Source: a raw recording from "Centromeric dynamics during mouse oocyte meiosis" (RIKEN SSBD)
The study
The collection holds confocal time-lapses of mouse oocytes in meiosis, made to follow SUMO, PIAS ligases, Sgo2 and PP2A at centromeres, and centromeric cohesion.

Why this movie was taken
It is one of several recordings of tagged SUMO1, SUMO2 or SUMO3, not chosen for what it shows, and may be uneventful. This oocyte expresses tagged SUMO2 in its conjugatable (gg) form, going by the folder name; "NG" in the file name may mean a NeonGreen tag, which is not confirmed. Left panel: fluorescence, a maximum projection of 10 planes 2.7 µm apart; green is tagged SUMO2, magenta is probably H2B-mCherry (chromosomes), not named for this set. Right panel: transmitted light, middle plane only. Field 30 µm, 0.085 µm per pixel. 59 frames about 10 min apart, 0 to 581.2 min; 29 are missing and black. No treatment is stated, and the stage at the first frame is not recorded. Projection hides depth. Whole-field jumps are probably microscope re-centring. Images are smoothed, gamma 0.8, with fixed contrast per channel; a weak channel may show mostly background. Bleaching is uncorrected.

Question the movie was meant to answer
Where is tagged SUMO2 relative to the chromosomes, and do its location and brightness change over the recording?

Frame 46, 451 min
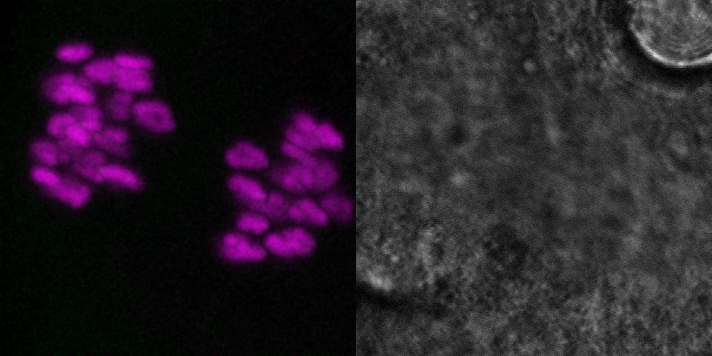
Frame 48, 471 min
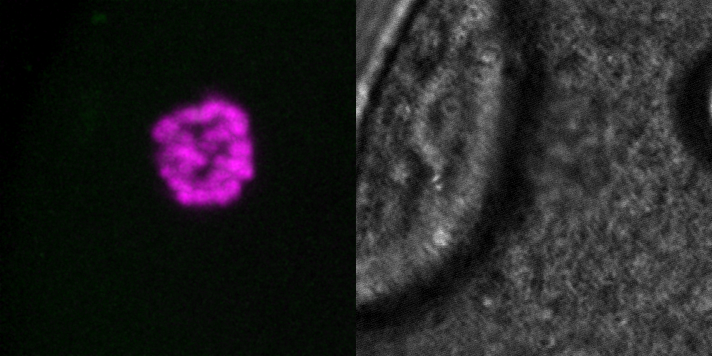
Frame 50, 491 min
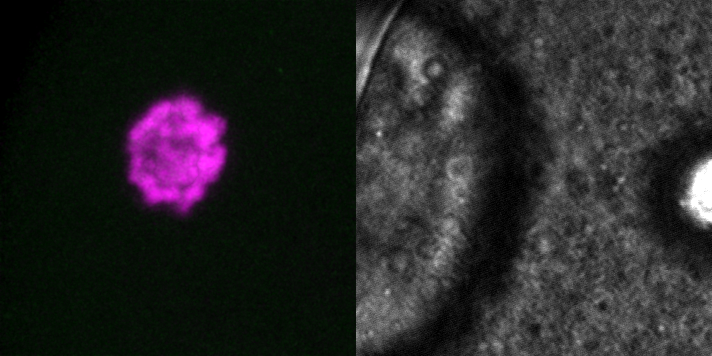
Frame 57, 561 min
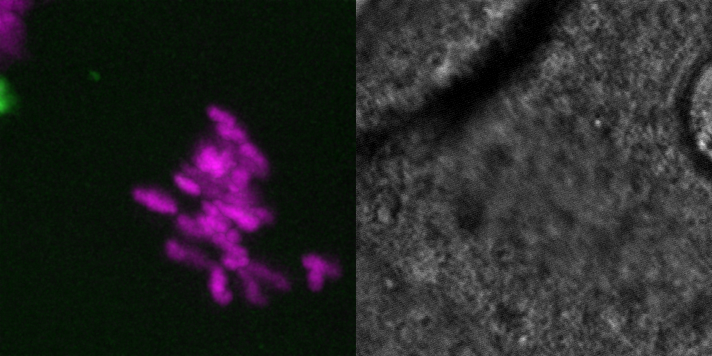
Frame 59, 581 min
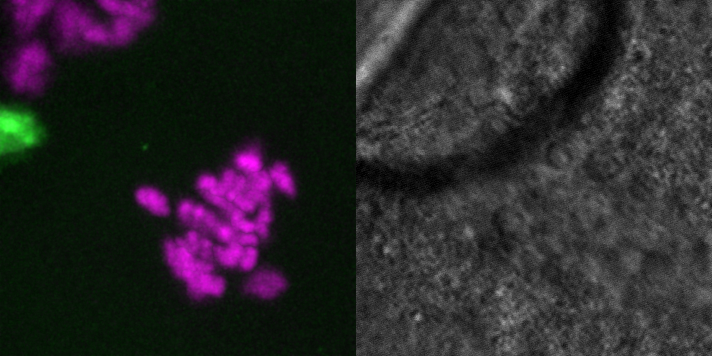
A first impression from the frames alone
Tagged SUMO2 loads onto chromatin between the two divisions and is removed as meiosis II chromosomes individualise. Seen: SUMO2 is weak on the separating sets at 451 min. By the notes' readings, its excess over cytoplasm is about five times higher at 471 min and peaks near 491 min. It halves by 531 min and is only a trace at 581 min. H2B rises far less at 471-491 min and stays bright while SUMO2 falls, so crowding, bleed-through or general bleaching cannot easily explain the whole cycle. Diffuse SUMO2 keeps rising during the loss, so supply is not limiting. Known: SUMO-2 acts on telophase chromatin in somatic cells. Inference: a conjugation burst at division exit, reversed by proteases, might help condensed chromatin pass between divisions without rebuilding a nucleus. The function is a guess.

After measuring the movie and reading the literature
SUMO coats egg chromosomes briefly between two divisions
In a mouse egg the small protein tag SUMO2 gathers over all the chromosomes just after the first meiotic division and has largely gone about an hour later; weaker versions appear in other eggs, and this is very probably the behaviour the source paper was written about.

Tests that could not be run come first. There is no conjugation-dead or inert-tag movie, no centromere marker, no raw depth stack and no perturbation. Conjugation, protease removal, the identity of the foci and any function are therefore untested.

What is seen: when this mouse oocyte leaves its first meiotic division, tagged SUMO2 covers the compact chromosome set and then goes. Its excess over local cytoplasm is about 1 on each separating set at 451 min, 7.7 at 471, 12.5 at 491, 5.1 at 531 and 1.2 at 581 min, the last within background. Masks elsewhere in the cytoplasm never exceed 0.65 at the two rising time points. Area per set hardly changes and integrated H2B at 581 min matches the peak, so projection overlap, bleed-through or general bleaching could not have produced the wave. Depth could have enlarged it, since the chromosomes are nearer the cell edge at the peak and diffuse green rises too.

Of four other dividing oocytes, two repeat it clearly (one SUMO1, one SUMO3) and two weakly (SUMO2 L9 and L16). L9's peak beats its local ring but not distant cytoplasm; L16's sets are cut by the field. The sister rises from late MI are smaller, about 1.5- to 4-fold. SUMO3 falls only to its late-MI ratio. The SUMO2 oocyte that never divides shows no wave, but its chromatin SUMO doubles during a long MI.

That last result counts against a simple rule that M-phase excludes SUMO. The rule has support in main and SUMO3, which lose prophase chromatin SUMO at meiotic entry, but I now rate it 40%.

Loss in the main oocyte is uneven. Between 491 and 531 min the lower quartile falls from 8.6 to 1.5 while the brightest 1% stays at 24. This foci-last order is clear only here, weakly in line in two, not supported in SUMO3 and untestable in L9.

The finding is real but probably not new. File names and topic point to Ding et al. 2018, whose title, seen in a reference list, names a post-anaphase SUMO pathway keeping centromeric cohesion into meiosis II; a later paper cites it for SUMO and PIAS after anaphase I. I could not open it. The nearest paper I opened shows SUMO-2/3 on anaphase I and MII chromosomes in fixed mouse oocytes, without a time course. Somatic cells use SUMO-2 on telophase chromosomes; worm oocytes lose SUMO in late anaphase. What may be left is the broad coat and its order of loss, which need 3D data, a centromere marker and a conjugation-dead control.

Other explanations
1. Crowding or projection overlap. Against in main: area per set unchanged; mean H2B up at most about 1.5-1.7-fold while SUMO rises 11-fold. 3% as sole cause in main; in L9 and SUMO1 L3, whose rises are only 1.5-1.8-fold, it cannot be excluded from mean excess, though SUMO/H2B also rises (0.031 to 0.051; 0.017 to 0.036).
2. Magenta bleed-through. Against: H2B is as bright in mid MI and at 581 min with almost no green. Under 1%.
3. Depth or focus near the cortex. Can enlarge the rise and the diffuse increase; cannot alone give 11-fold with H2B up 1.5-fold. Sole cause 3%, contributor 40%.
4. Growing supply of injected tag. Against in main: diffuse green stays high while chromatin green falls. Not a general argument: the background is near zero at the peak in L9 and SUMO1 L3. 5%.
5. Non-covalent binding or an inert tag trapped in chromatin. No control; not excluded. 20-25%.
6. Loss by degradation or dilution, not SUMO proteases. Not distinguishable here.
7. Foci retained only because the plate tilts and overlaps at 531 min. Bright SUMO pixels do sit on brighter-than-average H2B (1.51 times the mean), but that figure was already 1.48-1.56 at 491-511 min and H2B contrast did not grow (p99/mean 1.61-1.74, then 1.72). Less likely, 20%.

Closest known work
Nearest opened: PMC11496499, fixed mouse oocytes: SUMO-2/3 in the GV nucleus, on chromosomes in MI, anaphase I and MII (arms). Same: chromosomal SUMO-2/3 around the first division. Differs: no telophase time course, and SUMO reported on MII arms where our movie has little. What is left as new over it: the timed rise and fall after anaphase.
Nearest overall: Ding et al. 2018, Curr Biol (no PMC id; not opened; known): same cell, same stage, very probably these data.
PMC12436617 (opened): cites it; targets unknown; no SUMO imaging in the passages read.
PMC9194678 (opened): SUMO at pericentromeric heterochromatin of maturing oocytes and around meiotic chromosomes; no anaphase course in the passages read.
PMC8445599 (opened): HeLa, transient SUMO-2 on RepoMan in late telophase aiding lamin A recruitment; a nucleus forms there.
PMC6679583 (opened): worm oocytes, SUMO peaks in early anaphase I and falls in late anaphase; different timing.
PMC4268692 (opened): worm embryo, SUMO in nuclei, on the metaphase plate and in daughter nuclei; metaphase signal needs UBC-9.
PMC8206635 (opened): review, SUMO2/3 in the centromeric region in MI and MII.

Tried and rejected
Fixed-mask display values were affected by gamma, very bright green bodies outside the chromatin and empty background; redone per chromosome set, linearised, bright bodies excluded. First frames with only a small mask give spurious rings and were not used. My first draft counted L9 as a clear repeat; its peak does not beat distant cytoplasm, so it is now weak. My first draft took SUMO as tracking low CDK1; L15 speaks against a simple form of this. Continued diffuse rise during loss does not generalise to SUMO1 L3. Depth correction is impossible from projections. The bright green body between the sets at anaphase (L22, L16) and later beside the polar body looks like a midzone or midbody remnant and was not analysed.

